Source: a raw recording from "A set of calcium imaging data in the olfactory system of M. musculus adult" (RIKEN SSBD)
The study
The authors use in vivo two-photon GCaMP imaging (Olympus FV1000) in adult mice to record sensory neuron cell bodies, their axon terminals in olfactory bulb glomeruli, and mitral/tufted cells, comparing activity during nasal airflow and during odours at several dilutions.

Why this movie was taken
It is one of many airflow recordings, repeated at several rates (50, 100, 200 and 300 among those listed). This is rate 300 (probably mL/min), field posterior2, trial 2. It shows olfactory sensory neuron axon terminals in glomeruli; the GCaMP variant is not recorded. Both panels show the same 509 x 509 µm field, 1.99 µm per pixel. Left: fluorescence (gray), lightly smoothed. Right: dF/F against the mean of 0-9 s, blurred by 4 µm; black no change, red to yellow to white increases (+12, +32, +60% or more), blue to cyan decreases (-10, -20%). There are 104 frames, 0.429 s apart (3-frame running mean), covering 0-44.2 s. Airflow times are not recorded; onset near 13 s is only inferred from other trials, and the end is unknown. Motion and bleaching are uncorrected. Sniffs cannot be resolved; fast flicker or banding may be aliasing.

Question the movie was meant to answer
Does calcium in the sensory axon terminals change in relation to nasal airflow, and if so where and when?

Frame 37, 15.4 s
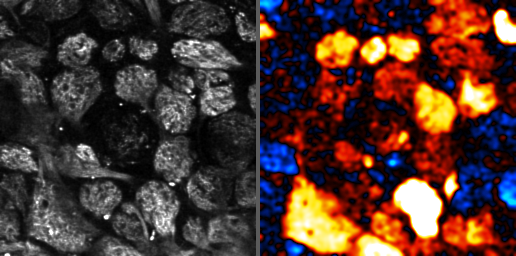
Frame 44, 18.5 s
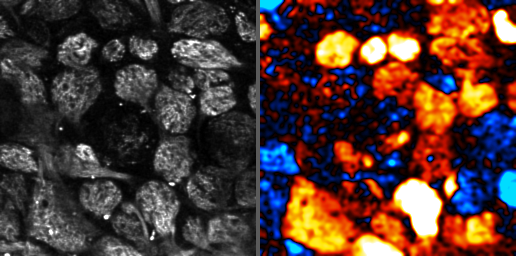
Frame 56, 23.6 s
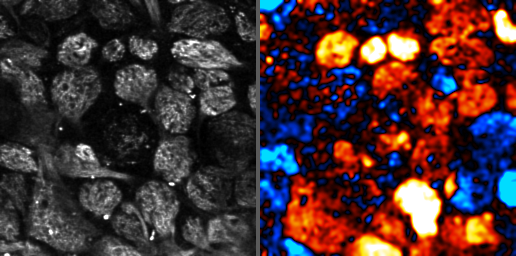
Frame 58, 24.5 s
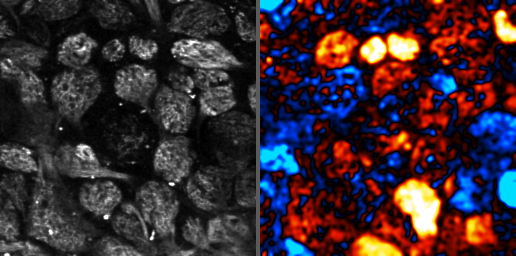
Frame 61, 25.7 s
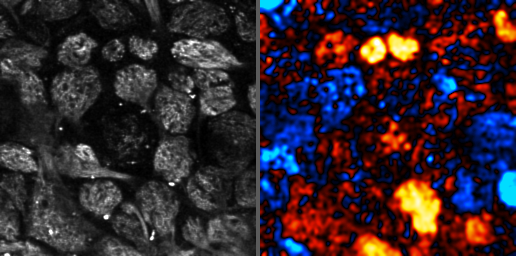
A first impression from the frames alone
Sensory terminals in some glomeruli lose signal during the response, with later onset and much slower recovery than the excited ones. Seen: these glomeruli are near baseline while the excited ones jump at 13.3-14.2 s. They turn negative from about 14.6-15.4 s and deepen over seconds (lower-right edge beyond -20%, nearly -30% in the notes). They recover only over the 10-17 s after the shared drop. Established: presynaptic GABA-B and D2 receptors can reduce calcium entry into these terminals. Inference: falling below baseline requires tonic calcium to lose, so either tonic firing stops or terminals are inhibited by active neighbours. A further explanation not weighed in the notes is haemodynamic: vessel dilation also starts 1-2 s late, lasts seconds and dims fluorescence. The whole-glomerulus outlines and opposite-signed neighbours favour a neural cause but do not prove it. Airflow-evoked suppression in the input axons is less expected than excitation.

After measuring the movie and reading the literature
Airflow dims some smell-input glomeruli while exciting others
At the time air is thought to flow through a mouse's nose, the smell-nerve endings in six glomeruli of one imaged field lose about a tenth to a half of their calcium-sensor brightness while neighbours brighten, and the same six dim in all six recordings checked, for reasons not yet tested.

What is untested comes first: these files hold no calcium-insensitive channel, no no-flow trial, no drug, no matched cell bodies and no depth measurement. The dips are seen; their cause is inferred.

Six hand-marked glomeruli dim in six of six movies of this one field, at rates 50 to 300. In the main movie the lower-right edge glomerulus falls about 46%, the top-left corner 48% and four others 14-19%. Depth is uncertain because the black level is unknown, but the differently computed right panel agrees in sign and is cyan for the two deepest. Masks drawn from two movies stayed negative in all four others for 8 of 11 printed masks; three small ones failed.

Display, averaging or motion are unlikely to make this. Shifts are under 0.3 pixel. In N1 all pixels scale together and the fibre pattern is kept, and the sign flips at glomerular borders beside excited neighbours. N3 did change fine structure, so a focus contribution there remains.

The timing claims are half right. The late onset is partly a slow fall: N1's fitted start lags excited P1 by -0.2 to +1.0 s in five usable movies. Its recovery does begin 1.1-2.4 s after P1 starts to fall, in six of six. But two excited glomeruli decay as slowly as N1 recovers, so 'much slower' is not general.

A neural fall in tonic calcium is the best account (about 82%). Sites differ in rate dependence, and N3 rebounds to +60% after rate 50 but not after 300, which one vascular or focus cause would not easily give. Against this, the delayed recovery is what a slower inhibitory or vascular process would give, and the spot references were inconclusive: one rose at low rates and one dimmed with its surround. Reduced firing in the nose is favoured over presynaptic inhibition because N1 is as deep when P2 has largely adapted, but a saturating or lasting inhibition fits too. Mechanics, washout of room odour, breathing and odour in the air line cannot be separated.

The record contains no paper text and the likely source could not be opened. The nearest paper opened, PMC6768483, reports negative or mildly suppressed sensory-input responses to external pressure changes; PMC7335155 mentions inhibitory responses to odours in these terminals; PMC3578271 held that terminals never show them. This is a repeatable new case of a known kind. What may be new is the depth beside excited neighbours and, from one glomerulus with single trials at low rates, an off-rebound that shrinks as flow rises.

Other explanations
1) Presynaptic inhibition (GABA-B/D2), about 30%. For: delayed recovery (6 of 6 movies). Against: N1 is as deep at rate 50 as at 300 although P2 falls from about +42% to +8% at 19-24 s. This is weak: P2's early peak is larger at 50, P1 stays excited, and a saturating or lasting inhibition fits. Published work opened describes it as largely intraglomerular.
2) Haemodynamic dimming, about 9%. For: slow and delayed, especially at offset; the N4 spot changed by +1 to -23%, comparable to its surround (-8 to -16%). Against: size up to about -46%, opposite signs a few pixels apart, overshoot to +60% confined to N3's outline. Reference spots do not settle it: (61,128) was steady at rate 300 (-3 to +2%) but its net signal rose 15-25% at 50-200, so it is not a clean standard; several spots are clipped. Vessel diameter was not measurable.
3) Focus shift, about 7%. Against for N1: structure kept, one scaling factor, while weakly excited controls changed at least as much (0.76-0.87). For: those same control changes could reflect some z movement, N3 changed structure, and I could not measure z.
4) Bleaching, drift, projection or averaging, about 2%: the flat 12 s before flow and recovery to -7% by 40-44 s argue against bleaching. The files are single-plane; the 3-frame mean smears timing by about 0.4 s, and clipping or scaling can change depth, but neither makes opposite-signed neighbours. N6 at rate 50 drops again (-17%) at the very end along with other sites, so late frames there are less reliable.

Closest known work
Nearest: PMC6768483 (opened). OMP-GCaMP6f sensory-input glomeruli with clean air and vacuum: lateral bulb responds negatively to vacuum off; dorsal bulb shows 'only mild response suppression' with intermediate pressure changes. Same: flow- or pressure-related decreases in sensory input. Left as new here: deep (-38 to -46% in N1, scale uncertain) sustained dips beside excited neighbours, and site-specific rate dependence with an off-rebound in one glomerulus.
PMC7335155 (opened): sensory-axon and cell-body imaging with odours; inhibitory responses more easily detected in glomeruli than in cell bodies. Same sign and signal, different stimulus. It cites Inagaki et al. 2020 (widespread inhibition in OSNs), which I could not open.
PMC3578271 (opened): inhibited glomeruli, argued to be postsynaptic because such responses had 'never been observed' in receptor axon terminals. The present movies look contrary.
PMC13116878 (opened): tonic, partly airflow-driven basal activity differing between glomeruli; no evoked dips in terminals in passages read.
PMC6597857 (opened): clean-air suppression in tufted/mitral cells, not in sensory axons in passages read.
PMC9352350, PMC12506969 (opened): nothing matching in passages read.
PMC6596515, PMC7744432: not available.

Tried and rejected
Motion, duplicates and saturation: do not explain it. Automatic negative masks: 8 of 11 printed masks held in all held-out movies; some merged glomeruli, and three small ones failed, most likely registration/focus differences or noise. Very dark gaps: no consistent change, too noisy to judge vessels. Bright spots as calcium-insensitive references: clipped, neural or unstable between rates, so the test is inconclusive. Glomeruli meant as unresponsive controls (C1-C4) were weakly excited or biphasic, so there is no true no-response control. Several offset and onset fits hit bounds or had large errors and were not used (P1 at 100, P2 offset). Source and several core papers not in the open collection.

